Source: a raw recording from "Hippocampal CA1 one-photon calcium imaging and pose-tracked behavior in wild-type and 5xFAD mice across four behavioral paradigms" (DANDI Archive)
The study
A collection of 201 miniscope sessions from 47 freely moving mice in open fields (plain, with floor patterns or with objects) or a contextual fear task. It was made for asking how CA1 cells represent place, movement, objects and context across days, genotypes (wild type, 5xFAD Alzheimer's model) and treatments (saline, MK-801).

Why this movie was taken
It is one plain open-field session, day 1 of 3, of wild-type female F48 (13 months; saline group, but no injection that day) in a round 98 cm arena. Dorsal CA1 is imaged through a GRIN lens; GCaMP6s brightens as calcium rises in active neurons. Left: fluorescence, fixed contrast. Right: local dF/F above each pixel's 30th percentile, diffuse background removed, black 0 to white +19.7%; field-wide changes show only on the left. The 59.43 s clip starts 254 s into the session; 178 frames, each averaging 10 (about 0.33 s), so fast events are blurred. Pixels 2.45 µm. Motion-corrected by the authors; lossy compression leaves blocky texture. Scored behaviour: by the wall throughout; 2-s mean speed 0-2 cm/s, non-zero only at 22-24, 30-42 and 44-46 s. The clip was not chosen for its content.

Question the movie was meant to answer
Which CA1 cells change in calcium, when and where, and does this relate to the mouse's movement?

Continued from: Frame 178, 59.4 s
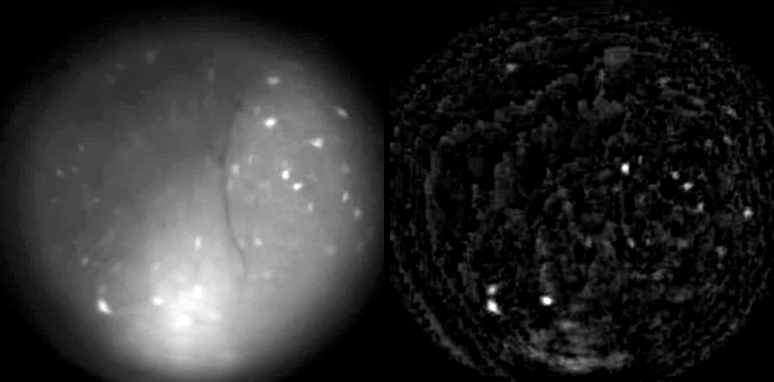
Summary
CA1 pyramidal neurons share inputs but fire selectively. Spike bursts admit calcium, which GCaMP6s reports as a fast somatic rise and a slower fall as the calcium is cleared. While the mouse was scored immobile (0-22 s), CA1 passed activity between small groups of cells, with scattered recruitment at 15.8-16.5 s and 19.5 s. Wider recruitment came at 22-24 s, followed by near silence with marginal cells still active. From 30.2 s, as scored movement began, many cells rose, and the active set stayed several times larger than before until movement ended. Cells then diverged: two chain-side cells stayed active for about 3 s, others burst briefly, and a trio rising at 34.6 s did not re-form when one member fired again at 37.9 s. Activity peaked near 40.6 s, ran down by 44.3 s and rebuilt by 46.0 s during a short movement bin. After the stop most cells faded, but two stayed strongly raised to the end, with smaller lasting rises in several somata that were bright at rest, while broad recruitment returned at 57.8-58.1 s without scored movement. The haze often rose alongside, so some weak signals may reflect neuropil calcium or focus.

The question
Partly answered. The movie shows when and where cells change: scattered somata beside the vessel, in the hazy patch, around the chain and on the opposite flank, with staggered time courses. Activity does go with movement in this clip: new transients began about 6 times a second in the scored movement bins and about 2 times a second outside them, and shifting those bins in time never matched this contrast. The link is neither strict nor proven causal. Cells were active from 0.0 s at zero speed, broad recruitment occurred at 19.5 s and 58.1 s without scored movement, and the 30-42 s period dominates the contrast. The haze also rises with movement, so part of the increase may be background or focus. In three other recordings of this dataset, active-cell counts followed movement in two but not in a third, almost constantly moving mouse. Movements of 1-2 cm/s may also stand for grooming, head turns or arousal. Three slow episodes and 2-s averages prevent a firmer test, and a nearly stationary mouse by the wall cannot reveal place fields.

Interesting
1. The tailed marginal soma and the one beyond the upper vessel rise between 33.6 and 40 s and stay raised to 59.4 s, across movement and immobility. About eight other spots, mostly somata bright at rest, gain smaller lasting signals in the same period. This could reflect persistent firing, a place signal at one location, slow clearance in strongly expressing cells, or a small lasting focus shift. Their unequal sizes and start times argue against focus alone. I am fairly confident that the signals persist, but not why. Full-rate traces beside an activity-independent marker, matched to position on return visits, would help separate these.

2. Cells change partners: the trio rises together once, although two of its members were co-active near 13 s, and the patch-edge pair lights together four times (in the first 2 s and at 31, 51.0 and 55.1 s) while signal at the upper site appears alone at 16.8, 38.9 and 46.3 s. That site changes between tapered and compact shapes, so two overlapping cells may be mixed there. CA1 may combine flexible and recurring groups; confidence is low with so few events. Comparing coactivity with time-shifted traces across all three days, ideally alongside ripple recordings, would test this.

3. The brightest resting somata seldom show sharp transients; most change slowly, and several rise lastingly after 30 s. They may express more GCaMP, be unhealthy, or fire so steadily that the baseline hides it. I am sure of their brightness, not its cause. Longer raw traces, histology and an activity-independent marker could distinguish these.

